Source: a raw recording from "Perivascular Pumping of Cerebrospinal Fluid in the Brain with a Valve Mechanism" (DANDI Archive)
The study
The authors image penetrating branches of the middle cerebral artery in living mice by two-photon microscopy, at depths of 0 and 100 µm, and ask how motion of the arterial wall might act on cerebrospinal fluid in the spaces around these vessels.

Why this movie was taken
It is one of a set of 90 s recordings from several mice, made with air puffs to the whiskers to study functional hyperemia, the blood-flow response to neural activity. It was not picked for what it shows and may be uneventful. Female C57BL/6JRj mouse, 87 days old, upper plane (0 µm). FITC dye in the blood (excited at 910 nm) makes vessel lumens bright, so their width reports diameter; vessel walls and surrounding fluid are not labelled. One grayscale panel: the round profile near the centre is the penetrating artery in cross-section, with other, unnamed vessels around it. Baseline 0 to 30 s, air puffs 30 to 60 s (protocol timing), no stimulus 60 to 89 s. Raw imaging was about 113 frames per second; each movie frame averages 57 raw frames (0.5 s), so heartbeat pulsation is not resolved. Contrast is fixed, motion and bleaching are uncorrected, and comb-like edges are a scan artefact. Scale not recorded.

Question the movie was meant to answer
Does the artery's diameter change around whisker stimulation and, if so, when and how?

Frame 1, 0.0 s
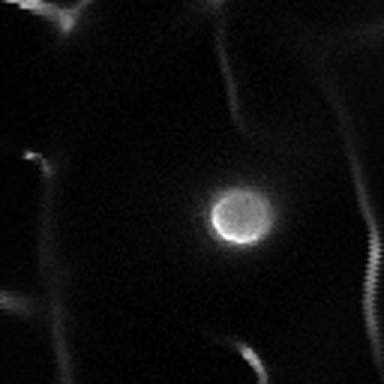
The penetrating artery carries blood from the middle cerebral artery's surface branches down into the cortex, and its resting width is set by the tone of the circular smooth muscle in its wall. In other work, active neurons and their neighbours (interneurons, astrocytes, endothelium) relax this muscle through signals such as nitric oxide, prostanoids and potassium, so the artery dilates within a second or two and flow rises. The whisker puffs, due at 30 s, will test that response here. A widening artery would also press on the fluid-filled space around it, which is why wall motion matters for cerebrospinal fluid, though neither wall nor fluid is labelled.

The artery is now at baseline, open and nearly round in cross-section, with plasma FITC filling its lumen. Red cells exclude the dye, and their rapid passage averages into a duller core. The brighter rim along one side is probably a red-cell-poor plasma layer against the wall, its one-sidedness perhaps reflecting a tilted vessel or uneven flow. Thinner vessels nearby, of unknown type, run partly in plane and also carry dye, so they are perfused by plasma. One frame cannot show whether arterial tone is steady; this width is only the starting reference.

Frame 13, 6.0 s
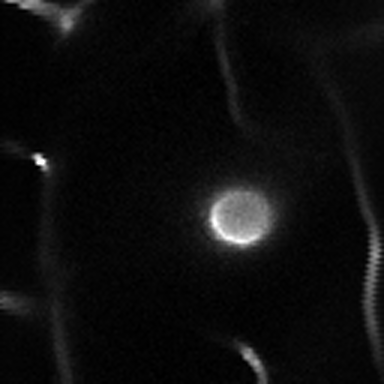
The artery's smooth muscle is probably easing its tone slightly: the lumen widens by about 1.5 to 2% over six seconds, mostly in a small step near 2 s, and then holds. That is several times the frame-to-frame flicker of about 0.3%, though a slight settling of the focal plane at the start could contribute. It comes long before the puffs, so resting tone is not perfectly steady here. The brighter plasma rim stays on the same side, which fits a lasting cause such as vessel tilt or a stable flow profile better than a passing disturbance.

Blood in one thin vessel, probably a capillary, is behaving less evenly. At its sharp bend the plasma signal brightens, dims and shifts along the lumen from second to second, ending as a compact bright pocket. Brisk red-cell traffic would average out within each half-second frame, so cells here are probably moving slowly or briefly stalling, with plasma collecting in the gaps between them. A small focus shift could also brighten a bend, but the neighbouring vessels look steady. This local variability does not match the artery's small, smooth change.

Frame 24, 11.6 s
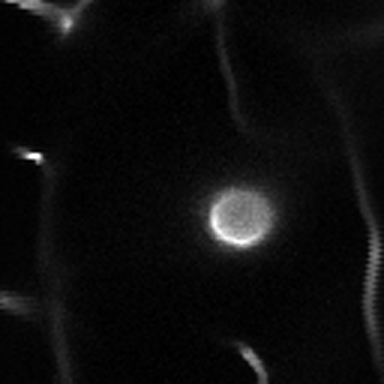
The artery's smooth muscle goes on easing its tone slowly: by 11.6 s the lumen is about 1% wider than at 6 s and nearly 3% wider than at the start. The drift is steady over many frames, so it is more than flicker, and it is most likely a slow spontaneous relaxation or a slight settling of the focal plane. Either way, the reference width before the puffs is still moving.

The thin vessel's bend now gives better evidence for a stall. From about 7 to 10.6 s its plasma keeps nearly the same pattern, a bright pocket at the corner separated by a dark gap from a dimmer stretch, though brightness varies. Flowing red cells would blur such a pattern within each frame, so the gap is probably a blood cell that has nearly stopped. By 11.6 s the arrangement has changed: plasma fills the side limb up to the corner, and the gap is gone. The cells have probably shifted or briefly moved on, but the direction cannot be told. Brief capillary stalls are known in resting cortex, most of them shorter than 8 s [PMC10495839], and the slowly widening artery gives no sign of an upstream cause here. Local focus drift remains possible.

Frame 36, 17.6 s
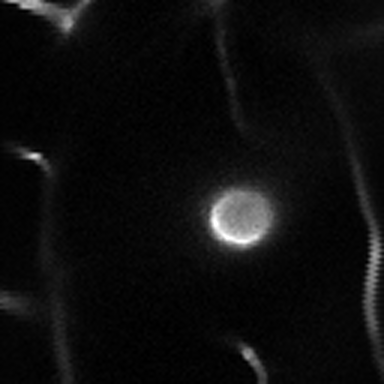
The artery's smooth muscle lets the lumen reach a plateau at about 13 to 15 s, roughly 1% wider than at 11.6 s, and then tightens a little, so that by 17.6 s the vessel is about 1.5% narrower than that plateau. These are slow spontaneous changes spread over several seconds, with the lopsided plasma rim unchanged. The resting artery therefore wanders by a few percent without any puff, and a response will have to stand out from that.

Blood at the thin vessel's bend still moves in stops and starts. At 13.6 s a dark gap, probably a blood cell, again splits the plasma between side limb and corner. Bright plasma fills the corner at 14.6 s, is displaced into the side limb at 15.1 s, and is back from 15.6 to 16.6 s, so cells are entering and leaving the turn within a second. By 17.6 s the signal is dimmer and runs around the bend, as expected if red cells are moving and averaging with plasma. A focus shift could also dim it. The changes are faster than anything in the artery, which suggests a local cause, such as cells slowing at the bend.

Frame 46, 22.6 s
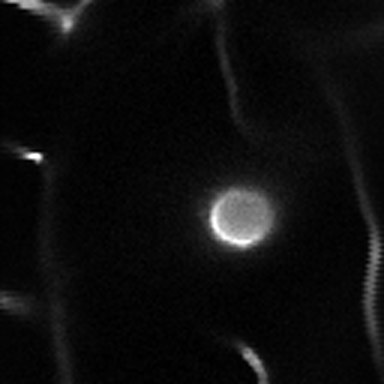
The artery's smooth muscle finishes one small swing of tone: the lumen is at its narrowest near 18 to 19 s, about 2% below the earlier plateau, and widens again by 22 s to where it was. The dip takes a few seconds in and out, in the range of slow spontaneous vasomotion, and the one-sided plasma rim does not move. Single whisker responses in cortex are often small compared with such resting fluctuations [PMC8270975].

Blood at the thin vessel's bend starts and stops again. At 18.6 s the plasma is dim and split by a dark gap, probably a blood cell; by 19.1 s a bright pocket ends at the corner, and at 20.1 s plasma extends around it. From 21.1 to 22.6 s the bright pocket is back, with only brief, faint plasma beyond the corner. This fits cells repeatedly slowing or lodging at the turn, where a narrow lumen forces them to deform. The pocket's return to the same place could also partly reflect the vessel leaving the focal plane there, but its changing extent suggests shifting contents, unless focus wavers locally.

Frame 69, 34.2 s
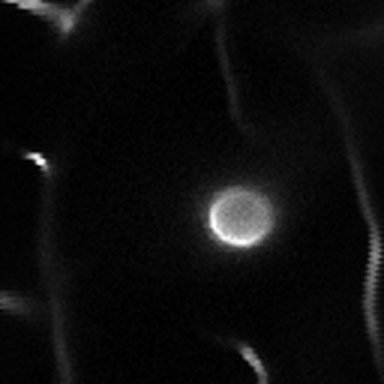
The artery's smooth muscle has just begun to relax, about four seconds into the scheduled puffs. The lumen holds its width from 22 s through the end of baseline and across 30 s, within about half a percent, then starts to widen between 33 and 34 s and is 1 to 2% wider at 34.2 s. The change is small but rises over consecutive frames, most clearly on the side with the bright plasma rim. In other work, whisker-evoked dilation in awake mice mostly starts one to three seconds after the puff [PMC7758506], so this onset is slightly late for a response. Resting tone has already drifted by this much, so the link to the puffs is probable rather than shown.

At the thin vessel's bend, the plasma pocket that had ended at the corner trails a faint thread past it by 26.7 s. By 30.2 s bright plasma fills the turn, dims at 32.2 s, then brightens again just beyond the corner. The blood cells have probably shifted, opening the turn to plasma. Because this began before the puffs, it looks like continued stop-and-start flow, or slight focus drift, rather than a stimulus response.

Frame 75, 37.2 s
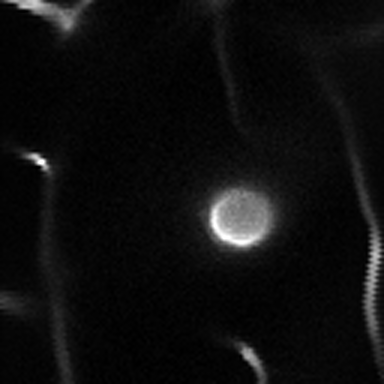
The artery's smooth muscle relaxes briefly and tightens again: the lumen peaks at 35.2 s, about 2% wider than in late baseline, and is back to its earlier width by 37.2 s. The wall moves mainly on the side of the bright plasma rim while the opposite edge stays put, and the long vessels nearby do not shift with it, so the artery is widening rather than sliding. Other recordings in this series, including one at this same site, show larger dilations with the same timing, which makes a weak whisker-evoked response the likeliest reading. It remains small against the slow drift of resting tone, and a slight focus change cannot be fully excluded.

At the thin vessel's bend, plasma signal falls sharply along the whole turn at 34.7 s, recovers by 35.2 s, peaks at 35.7 s, then dims past the corner at 36.2 s before brightening there again by 37.2 s. Blood cells probably entered the turn, displaced the plasma and moved on, so the stops look shorter than in late baseline. The vessel's long limb is slightly clearer now, so a small focus shift may contribute. The refilling coincides with the arterial dilation, but similar refilling occurred in baseline, so it is not evidence of increased flow.

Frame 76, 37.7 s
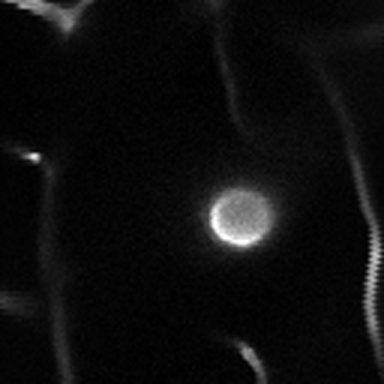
The artery's smooth muscle has returned to its earlier tone nearly eight seconds into the scheduled puffs. The lumen at 37.7 s is as wide as at 37.2 s, within half a percent or so, close to its late-baseline width, so the brief dilation has ended and no second one is starting. The plasma rim looks a little brighter and the long vessels shift slightly together in this half second, as a small tissue movement would cause.

At the thin vessel's bend, plasma that reached around the turn is now confined to a compact pocket on the side limb, with a dark gap and only a dim trace beyond. A blood cell has probably moved into the turn and displaced the plasma, restoring the arrangement seen in baseline; the direction of travel cannot be told from one half-second step. The small movement may contribute. The familiar pattern gives no sign of a puff-driven flow change.

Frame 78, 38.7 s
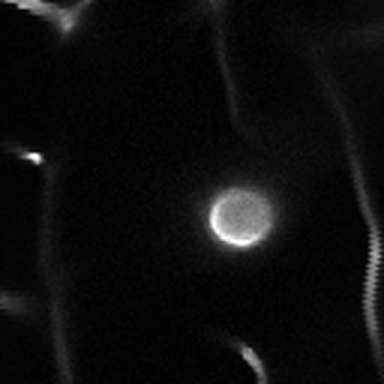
The artery's smooth muscle is holding near its late-baseline tone almost nine seconds into the scheduled puffs. The lumen at 38.7 s is at that resting width within half a percent, with its plasma rim unchanged, so the relaxation that peaked near 35 s has not been sustained even though the puffs should be continuing. Dilation that fades during a long stimulus could reflect neurons adapting, but neural activity was not recorded.

At the thin vessel's bend, the plasma pocket stays in place through 38.2 s, then brightens by 38.7 s and reaches a little further around the corner. The blood cell blocking the turn has probably yielded slightly, letting plasma advance, while the dim stretch beyond suggests no full release. However, this vessel's long limb and the long vessel on the far side of the artery both dim over the same second. Such distant vessels fading together points to a small focus shift, which could also have brightened the bend, so the evidence for cell movement here is weak. The artery, cut across its axis, would be little affected.

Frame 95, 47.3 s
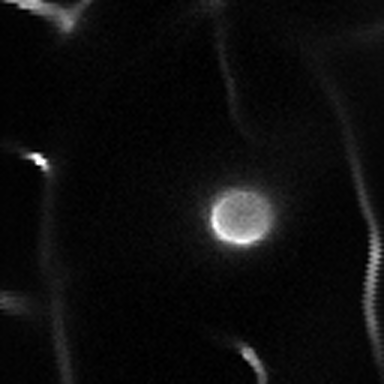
The artery's smooth muscle is slowly tightening while the scheduled puffs continue. The lumen holds its width to about 41 s and then narrows gradually, ending some 2.5% narrower at 47.3 s than at 38.7 s, with its outline and one-sided plasma rim otherwise unchanged. The narrowing builds over many frames, so it is more than flicker. After the brief dilation near 35 s, this could be a rebound of tone or simply the next slow swing of resting vasomotion, and the movie cannot separate the two.

At the thin vessel's bend, the plasma pocket reaches slightly around the corner at 40.2 s, dims by 41.8 s and is compact again at 43.3 s. By 44.3 s plasma fills the turn, and it looks nearly the same at 45.8 and 47.3 s. Blood cells have probably shifted out of the turn and the column has then nearly stopped, now with plasma at the corner. The thread near the artery shows more of its tip, so a slight focus shift may contribute. Similar pauses occurred before the puffs, so this need not be a response to them.

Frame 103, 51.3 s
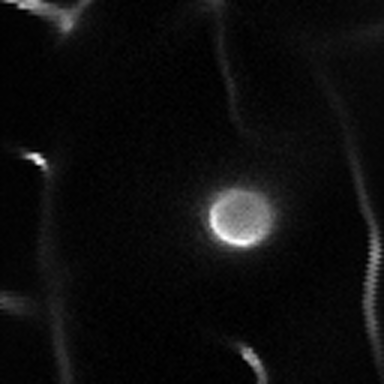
The artery's smooth muscle begins to relax again about 20 s into the scheduled puffs. The lumen stays near its 47.3 s width until about 49.8 s, then widens frame by frame and is roughly 3% wider by 51.3 s, a little above its late-baseline width. The rise is faster than any slow swing since the first seconds and runs in one direction, so it is a dilation in progress rather than flicker. Its cause is open: a renewed response to the puffs is possible, but so is a spontaneous dilation from whisking or fidgeting, a common source of arterial dilation in awake mice [PMC8802326], and behaviour was not recorded.

Blood at the thin vessel's bend is moving again after the pause at 44 to 47 s. Plasma shrinks to the corner at 47.8 s as the side limb darkens, dims at 48.8 s, then sits in the side limb with a dark corner at 49.3 s. By 50.8 s it fills the turn again and stays there, dimmer, at 51.3 s. A blood cell passing from the side limb through the corner would fit, but the sampling is too coarse to establish direction. This movement starts before the artery widens, so it need not be a consequence.

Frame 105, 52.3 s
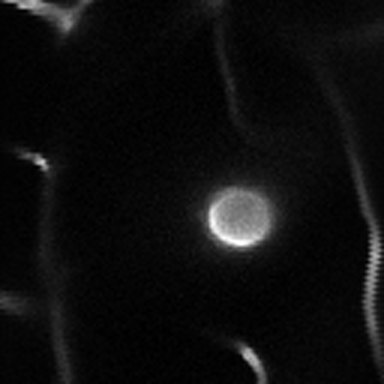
The artery's smooth muscle relaxes further about 22 s into the scheduled puffs. The lumen gains another 1.5 to 2% between 51.3 and 52.3 s, so it is now about 5% wider than at 47.3 s and 2% wider than before the puffs. The wall moves outward where the bright plasma rim lies and hardly at all on the opposite side, while the long vessels nearby stay in place, so the artery is dilating unevenly rather than being carried by tissue movement. The free side may meet less resistance from the surroundings, but that is a guess. Such outward wall motion is what would press on perivascular fluid, though no fluid is labelled.

At the thin vessel's bend, plasma dims step by step from 51.3 to 52.3 s, yet ends as an unbroken stretch reaching further along the side limb and around the corner. Red cells are probably passing through again, their dark bodies averaging with the plasma, as suspected at 17.6 s. However, the thread near the artery also shows more of its tip, so a focus shift could have revealed more of both vessels.

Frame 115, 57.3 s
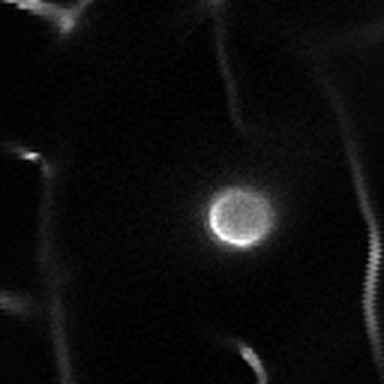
The artery's smooth muscle reaches its most relaxed state at 52.8 s and then slowly tightens. The lumen peaks nearly 3% wider than in late baseline, about 5% wider than at 47.3 s, and by 57.3 s has lost roughly 2% of its width, leaving it close to its pre-puff value. Rapid widening over about 2.5 s followed by slower narrowing is the usual shape of a smooth-muscle dilation. It is larger than the one near 35 s but comes 20 s after the scheduled start, so it cannot be tied to puff onset.

At the thin vessel's bend, plasma brightens around the corner at 53.3 s, retreats to a compact pocket in the side limb at 53.8 s, refills the corner by 54.8 s and is back in the pocket by 55.8 s. Blood cells have probably entered and left the turn. From 55.8 to 57.3 s the pocket and the dim plasma beyond the corner stay much the same, probably another near-stop. The same alternation occurred in baseline, so it need not reflect the dilation.

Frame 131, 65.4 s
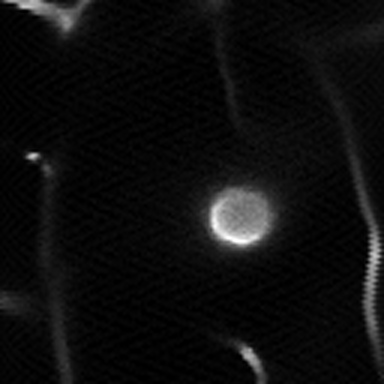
The artery's smooth muscle keeps tightening as the scheduled puffs end, apart from one brief pause. The lumen narrows to about its pre-puff width by 59 s, widens by 1 to 1.5% around 61 s, and then narrows steadily, to about 1.5% below the pre-puff width at 65.4 s. The small bump falls just after the puffs should stop; with so little excess over the slow swings of resting tone it may be unrelated. In other work, vessels that dilated during stimulation narrow again over seconds afterward, which this decline resembles.

At the thin vessel's bend, bright plasma fills the turn at 59.9 s. By 61 s it has split around a dark oval edged by a thin line of plasma, very probably a blood cell caught in the turn. From then to 65.4 s the pocket in the side limb and the weaker patch past the corner keep the same arrangement, while the pocket creeps very slightly toward the corner, so the column has nearly stopped for more than four seconds. The side limb's outer stretch also goes dark; since neighbouring vessels do not, its contents have probably changed. Similar stalls in baseline argue against an effect of the puffs ending.

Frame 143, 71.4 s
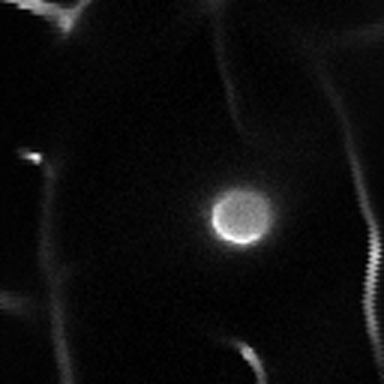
The artery's smooth muscle tightens clearly in the 11 s after the scheduled puffs end. The lumen narrows step after step, by about 3.5% from 65.4 to 71.4 s, with the same round outline and one-sided plasma rim. It is now about 5% narrower than just before the puffs and close to its width at the start of the recording. The decline began from the dilation near 53 s and has gone past the pre-puff width, so it could be a post-stimulus constriction, a slow swing of resting tone undoing the early widening, or partly a gradual change of focal plane, since distant vessels slowly brightened.

At the thin vessel's bend, the stall lasts until at least 66.4 s. By 67.4 s plasma bridges the corner where the dark gap had been, so the lodged blood cell has probably moved. By 68.4 s a brighter pocket ends at the corner, with plasma trailing outward along the side limb, and this pattern barely changes through 71.4 s, probably another near-stop. However, the long limb stays evenly dim, without the fixed gaps a stalled column might show, so part of this recurring pocket may mark where the vessel crosses the focal plane.

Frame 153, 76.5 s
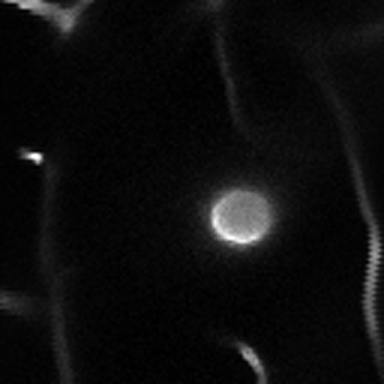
The artery's smooth muscle stops tightening and holds a narrower setting more than 16 s after the scheduled puffs end. The lumen reaches its narrowest near 72.5 s, recovers by about 1% by 74 s, and then stays level to 76.5 s, about 4% below its width just before the puffs. The one-sided plasma rim is unchanged. A post-stimulus constriction would look like this, but so would a return to the narrower tone of the first seconds of the recording, and a small change of focal plane may add to it.

At the thin vessel's bend, the plasma pocket stays at the corner throughout, ending slightly brighter and a little fuller. It has now kept nearly the same form for about 8 s. A blood cell lodged just past the corner could hold plasma this way. However, the long limb and the long vessel beyond the artery dim slightly while the thread near the artery becomes clearer, so focus has probably shifted a little, and such persistence also fits a vessel simply leaving the focal plane there.

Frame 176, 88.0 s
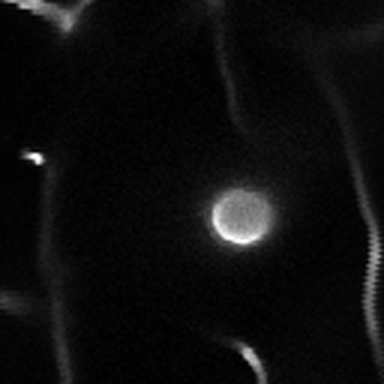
The artery's smooth muscle holds its narrower tone, with the lumen level within about 1% from 76.5 to 88.0 s and some 4% below its width just before the puffs. It stays near the width of the first frames, and neither recovers nor narrows further, 28 s after the scheduled puffs stop. The slow swings of the earlier minute have quietened too, so tone is now at its steadiest. Without a record of arousal or blood pressure, the reason for the lower setting is unknown, and a lasting change in focal plane could account for part of it. Heartbeat pulsation would be missed.

At the thin vessel's bend, plasma stays at the corner with almost no change and ends slightly fuller. The pocket has now kept its place for nearly 20 s, while earlier its contents rearranged from one frame to the next. That contrast favours a long stall, with a blood cell probably lodged just past the corner, over steady flow; most spontaneous cortical capillary stalls in other work last under 8 s [PMC10495839], so this would be a long one. A neighbouring curved vessel shows a little more of its tip, so focus may still shape how sharply the pocket ends.

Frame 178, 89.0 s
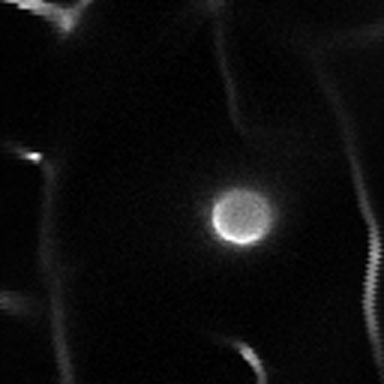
The artery's smooth muscle keeps its narrower tone in the last second, with the lumen's width and one-sided plasma rim the same at 88.0, 88.5 and 89.0 s within about 1%. The recording therefore ends with the artery about 4% narrower than just before the puffs, and not widening back.

Blood at the thin vessel's bend is moving again after the long hold. The plasma that filled the turn at 88.0 s becomes thinner and dimmer by 88.5 s while reaching further past the corner and out along the side limb. By 89.0 s it has drawn back to a compact pocket in the side limb, with a dark gap before the faint long limb. A blood cell leaving the turn and another entering it would fit, though the direction cannot be told. So abrupt a release, with the other vessels steady apart from a slightly clearer tip on the thread near the artery, supports a true stall until 88 s, and the artery did not widen to bring it about.

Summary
The penetrating artery feeds blood from the cortical surface into deeper tissue, and smooth muscle tone sets its width. In other work, whisker puffs relax this muscle within one to three seconds in most trials [PMC7758506], raising flow and displacing fluid around the vessel. Here the artery stayed round, but its tone was not constant. The lumen widened slowly by about 3 to 4% during early baseline, dipped near 18 s, and was steady from 22 to 33 s. It then dilated twice during the scheduled puffs, by about 2% at 35 s and nearly 3% at 53 s, and afterwards narrowed to about 4% below its pre-puff width, where it stayed. FITC plasma kept a brighter rim along one side throughout.

A thin vessel, probably a capillary, carried blood in stops and starts at a sharp bend. Plasma pockets and dark gaps rearranged within a second, then held for several seconds, before, during and after the puffs. The longest hold ran from 68 to 88 s and ended abruptly, so blood cells probably slowed, lodged and moved on, although focus may have shaped the picture.

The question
Yes, the diameter changes, but only by a few percent. Widening starts 3 to 4 s after scheduled puff onset, peaks at 35.2 s and is gone by 37.2 s. The artery then narrows by about 2% to 47 s, widens by about 5% from there between 50 and 52.8 s, and declines through the end of the puffs, with a brief bump near 61 s, to its narrowest near 72 s. These changes exceed frame-to-frame flicker (about 0.3%) and occur without matching blur of the lumen edge. The first is probably a weak evoked response: the same timing appears, with larger dilation, in another recording at this site (about 4%, then 6%) and in two other mice. The second is larger but comes 20 s after onset, so its cause is open. Baseline tone drifted by similar amounts, and puff delivery, neural activity and behaviour were not recorded, so one trial cannot prove that the puffs were the cause. The slow late narrowing may include some focus drift.

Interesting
1. Plasma at the thin vessel's bend held one pattern for nearly 20 s and then rearranged within a second. This could mean red or white cells repeatedly lodge where they must deform; most cortical capillary stalls in other work last under 8 s [PMC10495839]. I am fairly confident that the contents stop and shift, less so about the cell type. Fast line scans, labelled leukocytes and image stacks through the bend would test it.

2. The artery's wall moved unevenly in both dilations: the edge beside the bright plasma rim went outward while the opposite edge hardly moved. The surroundings may yield more on one side, which would displace perivascular fluid unevenly. Confidence is moderate, because vessel tilt with a small focus change could mimic it. Labelled wall and fluid, imaged at several depths, would help.

3. The artery dilated during the puffs in separate pulses, about 17 s apart here and also more than once in recordings from the same site and other mice. Repeated arousal or fidgeting, or slow vasomotion riding on the stimulus, could explain this. Confidence is low from single trials; averaging many trials with whisker and body video would separate these.

